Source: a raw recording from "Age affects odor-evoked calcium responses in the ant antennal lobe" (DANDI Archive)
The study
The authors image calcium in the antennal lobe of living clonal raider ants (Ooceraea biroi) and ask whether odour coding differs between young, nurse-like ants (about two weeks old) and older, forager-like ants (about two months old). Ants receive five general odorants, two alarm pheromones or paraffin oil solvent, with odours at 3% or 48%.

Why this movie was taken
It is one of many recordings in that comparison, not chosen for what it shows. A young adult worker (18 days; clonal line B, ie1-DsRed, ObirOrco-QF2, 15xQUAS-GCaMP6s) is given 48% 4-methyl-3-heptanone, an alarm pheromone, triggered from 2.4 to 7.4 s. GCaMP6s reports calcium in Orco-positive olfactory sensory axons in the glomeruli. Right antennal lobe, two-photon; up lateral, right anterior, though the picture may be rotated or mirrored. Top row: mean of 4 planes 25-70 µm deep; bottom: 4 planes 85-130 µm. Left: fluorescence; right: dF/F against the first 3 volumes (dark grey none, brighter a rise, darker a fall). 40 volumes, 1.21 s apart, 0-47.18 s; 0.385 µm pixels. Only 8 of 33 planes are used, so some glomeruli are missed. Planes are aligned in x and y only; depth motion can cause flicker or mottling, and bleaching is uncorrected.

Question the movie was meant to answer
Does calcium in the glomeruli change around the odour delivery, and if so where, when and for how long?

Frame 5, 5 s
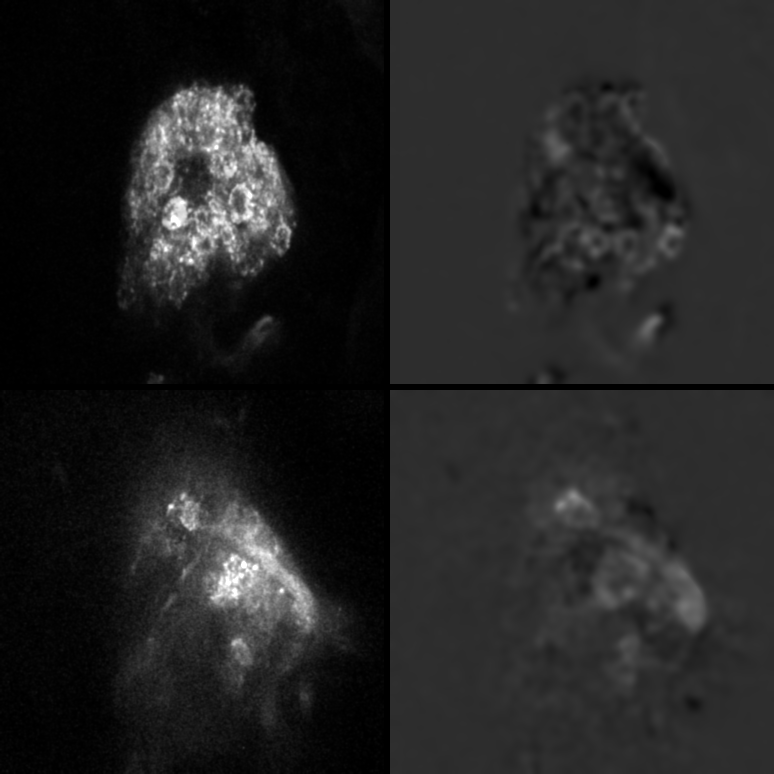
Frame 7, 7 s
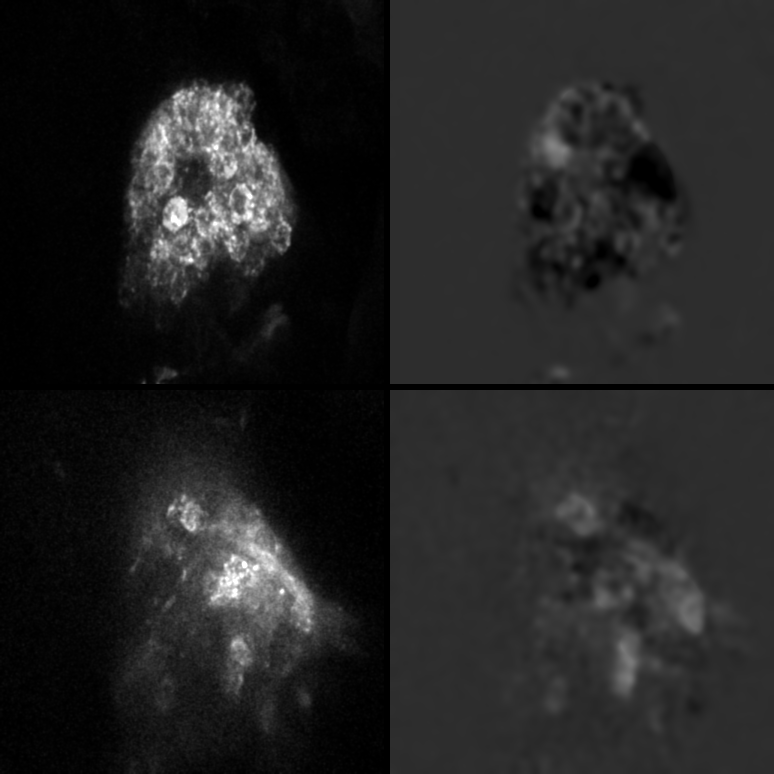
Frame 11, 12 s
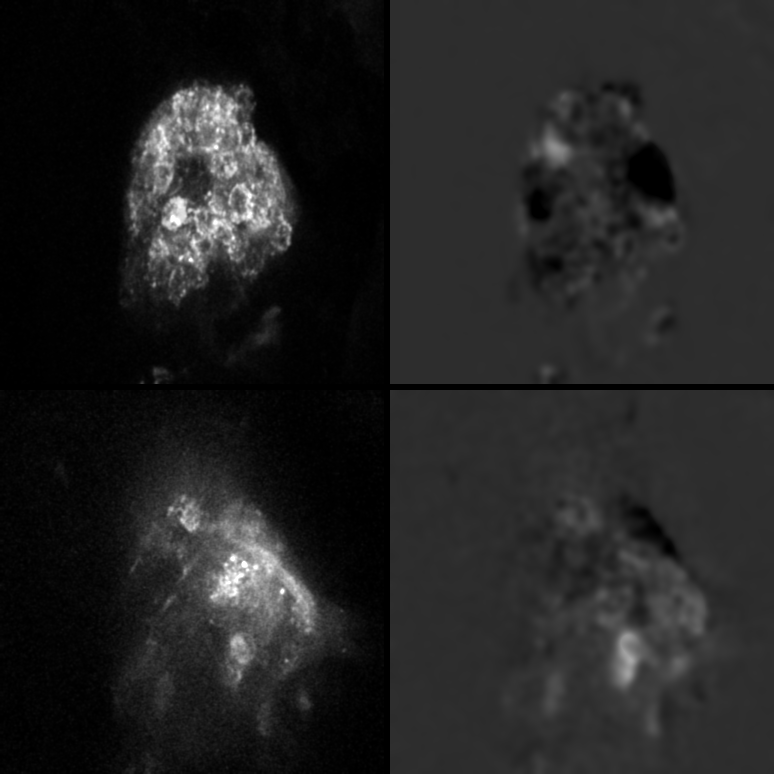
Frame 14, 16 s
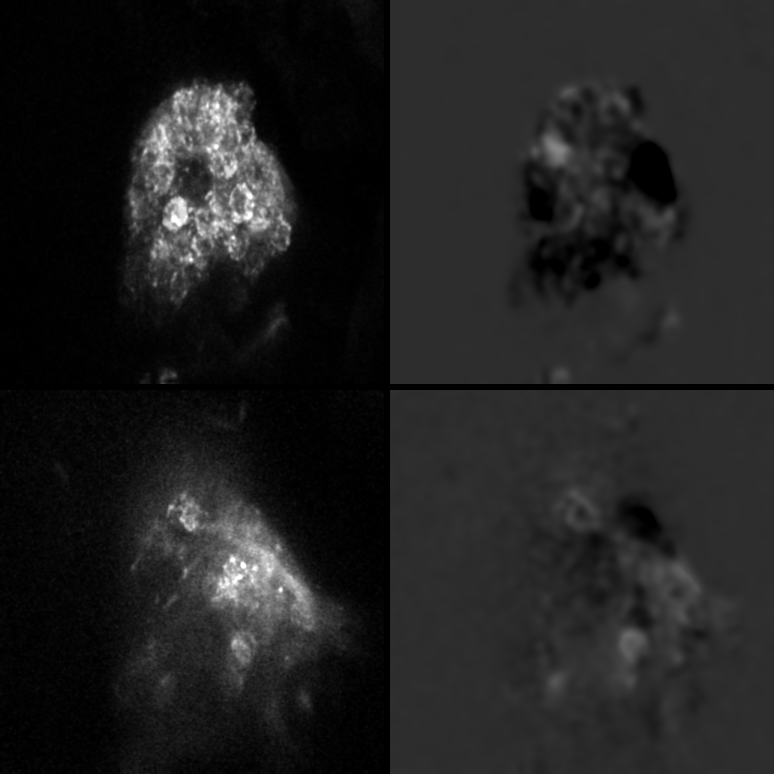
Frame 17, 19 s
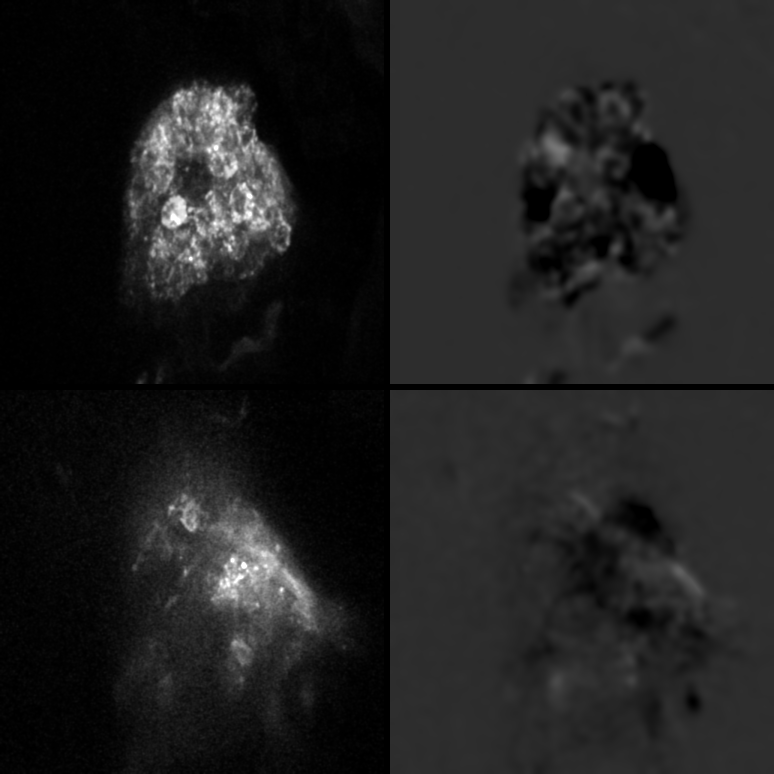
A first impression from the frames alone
One compact block of sensory axons loses signal around the pheromone and stays low for about 40 s. Seen: the block darkens in nearly every volume from 4-5 s, reaches about 40% below baseline by 16 s and is still 30-34% down at the end. It lightens only during the jumps at 24 and 33 s and darkens again one volume later. Its outline is smooth and glomerulus-like, unlike the mottling elsewhere, and my notes record the same darkening in a second trial. Inference: these axons may have high resting firing that the pheromone stops, through receptor-level inhibition or presynaptic GABA. Sensory inhibition by odours is known in fruit flies. A fall this large and long would mean that the alarm signal also removes a tonic input. Slow depth drift, bleaching of a bright structure and adaptation to the laser remain open.

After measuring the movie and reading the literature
Alarm odour may dim some smell axons
In both trials in which one young ant smelled an alarm pheromone, the same sharply bounded patch of smell-nerve endings lost about a third of its calcium-sensor glow, but a slight shift in depth is not fully excluded and two other ants did not clearly show it.

Sensory axons can fire at rest, so an odour can speak by silencing them. In this young clonal raider ant, 4-methyl-3-heptanone brightened a small patch of the antennal lobe while a larger patch on the opposite margin dimmed. The dimming is confirmed; its cause is not. No solvent trial, other odour at matching depth or full depth stack was available, and a test for pure dimming came out partly against it.

The patch covers about 255 µm², one large glomerulus or a few small ones. It lost 37% by 16 s, when the rest of the lobe had lost 7%, and ended about 30% down against 10-15% elsewhere. Its edge is sharp, and no other disc in the movie fell beyond 22%. Other movies, however, contain discs down 29%, in mottled or motion-prone areas. A smaller patch on the other side fell in parallel.

The patch returned in the other ketone trial of this ant: 2 of 2 trials, 98% overlap. There it mostly recovered relative to the lobe, so a loss lasting to the end is 1 of 2. It was not established in the two other ants: 1 of 3 ants. With the related alcohol the recording lies at another depth and cannot be compared.

Bleaching fails: the patch starts both trials 1.3-1.5 times as bright as the lobe and ends nearer 1.1-1.2. The fitted onset is 2.2 s, near the trigger, but only three volumes precede it.

Depth motion is the main rival. For a real fall: fine texture mostly persists (0.71-0.91), and deep planes gain under a tenth of the loss. Against: the lost signal resembles the baseline (0.74, 0.62) more than the later image (0.43, 0.28), so it is not simply a scaled copy. The picture averages four planes 15 µm apart; that averaging could let a bright layer slip into an unsampled gap, or could hide one dimming glomerulus among steady ones.

The best reading, about 60%, is an odour-linked loss of resting calcium in particular axons of this ant. Tonic firing and its arrest by receptor, neighbour or presynaptic inhibition are untested.

The paper reports only a very small negative deflection to propionic acid; its maximum projections and choice of excited glomeruli would hide a decrease. The nearest paper opened, PMC5676773, shows odours lowering calcium in fly sensory neurons. What would be new is the ant and the alarm pheromone; the group's earlier paper could not be opened. The next test is all 33 planes, three repeats, all ants and paraffin oil.

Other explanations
Small depth shift (about 20%): only 4 planes 15 µm apart are averaged, so a bright layer could leave a sampled plane for an unsampled gap without appearing deeper; the partial texture mismatch of the lost signal fits this. Against: sharp edge, little change around it, same block twice, no correlation with a motion proxy (Spearman 0.18, -0.18, not significant). 
Adaptation to scanning (about 8%): a start at 0 s fits worse (3.6 times in main, 1.6 times in 45219), but no depth-matched other odour is available to exclude it. 
Airflow or solvent effect (about 9%): untested here; the paper says each ant first showed constant baseline under paraffin oil. 
Bleaching (about 3%): block bright again at the start of the other trial and an abrupt fall; it can supply the slow lobe-wide loss. Laser power and gain were recalibrated at times, which the block-to-lobe ratio mostly cancels.

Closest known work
PMC5676773 (opened at passages), nearest: odours inhibit basal firing and lower GCaMP6m in glomeruli of Drosophila sensory neurons. Same: calcium decrease in sensory axons. Differs: fly and odours such as linalool. Left as new, if real: such a fall in ant sensory axons to an alarm pheromone. 
PMC2841603 (opened at passages): in the ant Camponotus fellah 12% of glomerular responses to aliphatic odours are calcium decreases. Differs: projection neurons, 1 s odours, attributed to local interneurons. 
PMC6957311 (opened at passages): chloride-sensor maps of odour-evoked inhibition in the fly. Differs: chloride, fly. 
PMC6451019 (abstract only): ephaptic inhibition between fly neurons sharing a sensillum; a candidate mechanism. 
PMC11265976 (opened): very small negative deflections to propionic acid. 
PMC13733831 (short text only, no match): spontaneous activity in the developing ant olfactory system.

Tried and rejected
Depth drift as the whole cause: disfavoured by edges, deep planes and motion proxy, not excluded. Bleaching: rejected. Scan-start adaptation: disfavoured. 
Withdrawn: the heptanol contrast. The estimated block position is flat there (within about 8% to frame 14, then up to -10%), but local template matching, which finds the block between ketone trials at 0.90, reaches only 0.42 in heptanol. Also withdrawn: that the left patch falls with heptanol. The falling regions in a check were picked because they fell; the best-matched position stays within about -6% apart from one frame, and the left template matches only a displaced heptanol frame (0.74), so this too is depth-limited. 
Homologue in other ants: ant B ketone has a region about 25% down relative to the lobe, slower and less compact, against within about 11% for ethanol there; registration is poor (0.43). Ant C is mottled. 
Deep planes of both ketone trials have a separate falling patch of about 20%, overlapping only 4-7% of the block; unexplained.

